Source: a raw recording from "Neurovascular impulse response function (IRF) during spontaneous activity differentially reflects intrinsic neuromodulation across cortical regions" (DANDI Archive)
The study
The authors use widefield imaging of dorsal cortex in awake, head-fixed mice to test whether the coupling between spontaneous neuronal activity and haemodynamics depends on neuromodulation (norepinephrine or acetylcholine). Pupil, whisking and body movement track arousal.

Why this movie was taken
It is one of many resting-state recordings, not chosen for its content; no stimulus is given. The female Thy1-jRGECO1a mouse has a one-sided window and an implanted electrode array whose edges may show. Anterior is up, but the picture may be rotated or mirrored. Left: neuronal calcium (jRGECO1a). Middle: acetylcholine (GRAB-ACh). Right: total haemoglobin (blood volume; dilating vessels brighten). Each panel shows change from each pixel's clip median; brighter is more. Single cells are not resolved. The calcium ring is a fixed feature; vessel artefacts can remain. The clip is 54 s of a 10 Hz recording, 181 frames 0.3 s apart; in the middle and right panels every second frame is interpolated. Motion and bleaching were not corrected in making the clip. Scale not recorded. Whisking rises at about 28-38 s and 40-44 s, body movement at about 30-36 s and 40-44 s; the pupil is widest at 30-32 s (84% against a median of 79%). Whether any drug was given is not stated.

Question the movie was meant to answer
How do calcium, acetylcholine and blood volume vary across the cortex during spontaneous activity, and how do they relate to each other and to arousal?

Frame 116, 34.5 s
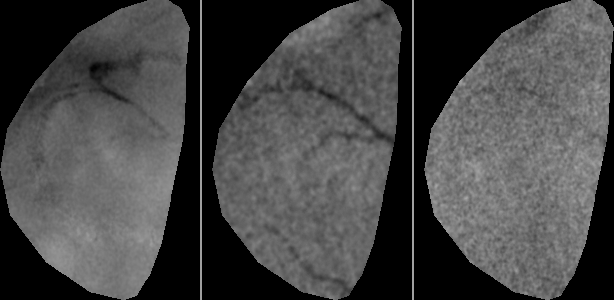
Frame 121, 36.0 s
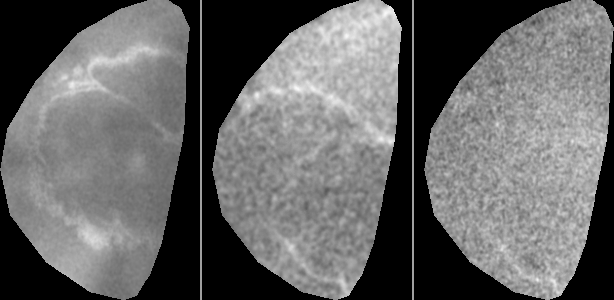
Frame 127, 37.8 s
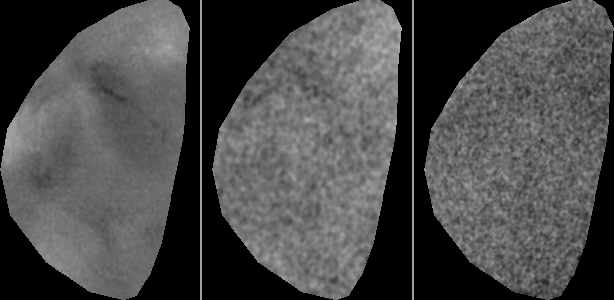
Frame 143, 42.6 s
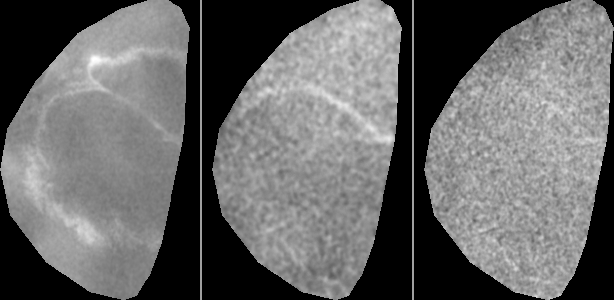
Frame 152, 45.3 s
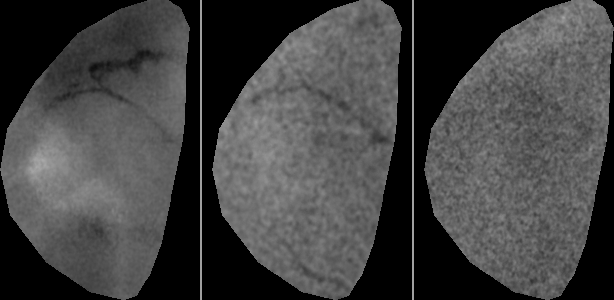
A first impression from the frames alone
Each of three acetylcholine surges is followed by a fall in blood volume while pyramidal calcium is high or has just been high. Seen: acetylcholine peaks near 33.0, 36.6 and 43.2 s, and blood volume reaches lows near 33.6, 37.2 and 44.4-45.0 s. Calcium is raised across the cortex at or just before each peak. In the quiet period before 28 s, blood volume instead rose about 1.2 s after calcium. Established: acetylcholine usually favours dilation, and norepinephrine can constrict. Inference: a co-released constrictor, probably norepinephrine, may override local dilation, making acetylcholine a marker of the state and not the cause. Earlier comparison with other recordings suggests this is not general across mice, so what sets its sign is the open question.

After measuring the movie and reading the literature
Blood volume drops after three acetylcholine surges
In one recording of one awake mouse, 3 of 3 acetylcholine surges around periods of movement were followed within about 0.6-1.8 seconds by a dip in cortical blood volume, but only the first dip was clearly below the level before the event, other mice differed, and the cause was not tested.

What fails first. Measured from its level 2-4 s earlier, blood volume falls clearly only at the first surge (-1.03, -0.04, -0.42 uM; p=0.22). No other movie gives a whole-window event fall beyond chance. Norepinephrine, blockers, HbO/HbR and movement-matched controls were not available, so the mechanism is untested.

What is seen. In 3 of 3 acetylcholine surges of this clip, blood volume drops by 0.8-1.1 uM from just before to just after the peak, reaching the three deepest minima of the clip. None of 116 circular shifts does as much, and 43 of 43 vessel-free tiles agree. Calcium is raised at all three. In the quiet first 28 s calcium is followed by more blood volume (+0.55 at 1.2 s); in the moving epoch by less (-0.56). Posterior calcium bursts at 7.5 and 21.3 s and an anterior one at 47.4 s, of overlapping size but without an acetylcholine surge, are followed by rises. The drop is nearly uniform although acetylcholine is stronger anteriorly.

How far it goes. The calcium-blood-volume reversal at high acetylcholine is present in 2 of 2 clips of this mouse and 0 of 3 clips from two other mice. Outside the main clip 5 of 7 acetylcholine peaks precede lower blood volume, with about half expected by chance. Positive zero-lag coupling in the other mice may itself reflect haemoglobin over-correction, which is inference.

Could processing make it? Interpolation, saturation and median subtraction cannot. Motion is harder to exclude: vessel lines flash during surges, and the third surge is not secure after regression on vessel contrast and haemoglobin. The drop lies in tissue and peaks when vessel contrast is small. Choosing 54 s of 600 s could exaggerate it.

Explanation. I favour arousal recruiting acetylcholine and norepinephrine together, with noradrenergic constriction curtailing dilation (about 40%). Axon imaging shows the two systems rising together at whisking. A biphasic vascular response is a serious rival (30%), because surges 2 and 3 start from a rise. Ordinary adult whisking is reported to raise blood volume.

Known already. The dataset abstract states that coupling fails at high arousal and that norepinephrine-linked constriction matters; it gives no acetylcholine result and the full paper was not found. PMC11177117 shows the same signals together without, in the passages read, this drop. What is left is a one-mouse illustration with a between-mouse difference to be tested on the full 10 Hz recordings.

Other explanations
1. Biphasic response (early dilation, then return or undershoot, possibly pyramidal-driven constriction), about 30%. For: surges 2 and 3 begin from HbT rises and surge 2 has no net fall from baseline (-0.04); 5 of 6 quiet HbT peaks also drop to or below zero within 2.4 s. Against: surge 1 has little prior rise and the deepest low; the opened paper considers neurogenic constriction unlikely at rest.

2. Movement/focus artefact or residual haemoglobin correction, about 15%. For: ACh-panel vessel contrast co-varies with calcium (0.66) and HbT (0.73) vessel contrast; its variability doubles from 0.21 before 28 s to 0.42 at 30-46 s; quiet ACh-HbT is -0.32 at zero lag; the 43.2 s surge is not among the eight largest residuals after regression on HbT and vessel contrast. Against: drop in 43 of 43 vessel-free tiles, after the ACh peak, when ACh-panel vessel contrast is small (+0.04, +0.33, -0.05); surges 33.0 and 36.6 s keep residuals of 1.6 and 1.3%.

3. Drowsy-to-alert transition (waking constricts arterioles), about 10%. For: patchy calcium and HbT maximum at 24-26 s, then calm. Against: HbT was already at -0.53 by 28.2 s; no EEG.

4. ACh constriction, or breathing/systemic pressure, about 5%; untested.

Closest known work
Nearest result: dandiset 001543 abstract (record, opened; no PMC id): same data, arousal-dependent failure of coupling and NE constriction. Left as new: at most the timing of HbT drops after ACh surges in one mouse.
Nearest paper opened: PMC11177117 (passages): calcium, GRAB-ACh and HbT together in awake mice; calcium-ACh covariance, hyperaemia with post-stimulus undershoot, haemodynamic correction. No ACh-linked fall in the passages read.
PMC10238096 (opened, passages): ACh and NA axons rise together at whisking; no haemodynamics in those passages.
PMC7758068 (opened, passages): whisking raises blood volume (opposite sign); waking constricts.
PMC10352318 (opened, passages): arousal from sleep lowers blood volume; mainly neonatal, some adult.
PMC12017770 (opened, passages): constriction from strong pyramidal firing; slices and anaesthetised mice.
PMC8802326 (opened, passages): pupil dilation and movement accompany raised blood volume.

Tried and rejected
- Vessels alone: rejected (43 of 43 parenchymal tiles).
- Chance placement of the short-window drop: unlikely (0 of 116 shifts), but the longer baseline test failed (p=0.22) and +-1.8 s gave p=0.10.
- Generality: not supported.
- Cross-validated regression in main: calcium -0.24, ACh 0.32, both 0.55, but both -0.36 in 767 and ACh kernels positive at zero lag in the other ACh mice; not used as proof.
- Tile ACh amplitude against HbT change r=-0.45, tiles not independent; weak.
- Could not run: motion registration on median-subtracted maps; movement-matched comparison (behaviour only in 2 s bins); HbO/HbR; NE; blockers; mutant sensor.
- Processing: median subtraction cannot create timing; interpolation adds only odd frames, and all peaks and lows used are on measured frames; saturation is below 0.5% of pixels. Excerpting 54 s of 600 s and the first reader's choice of three events could exaggerate the association; the authors' haemoglobin correction could alter ACh shape.

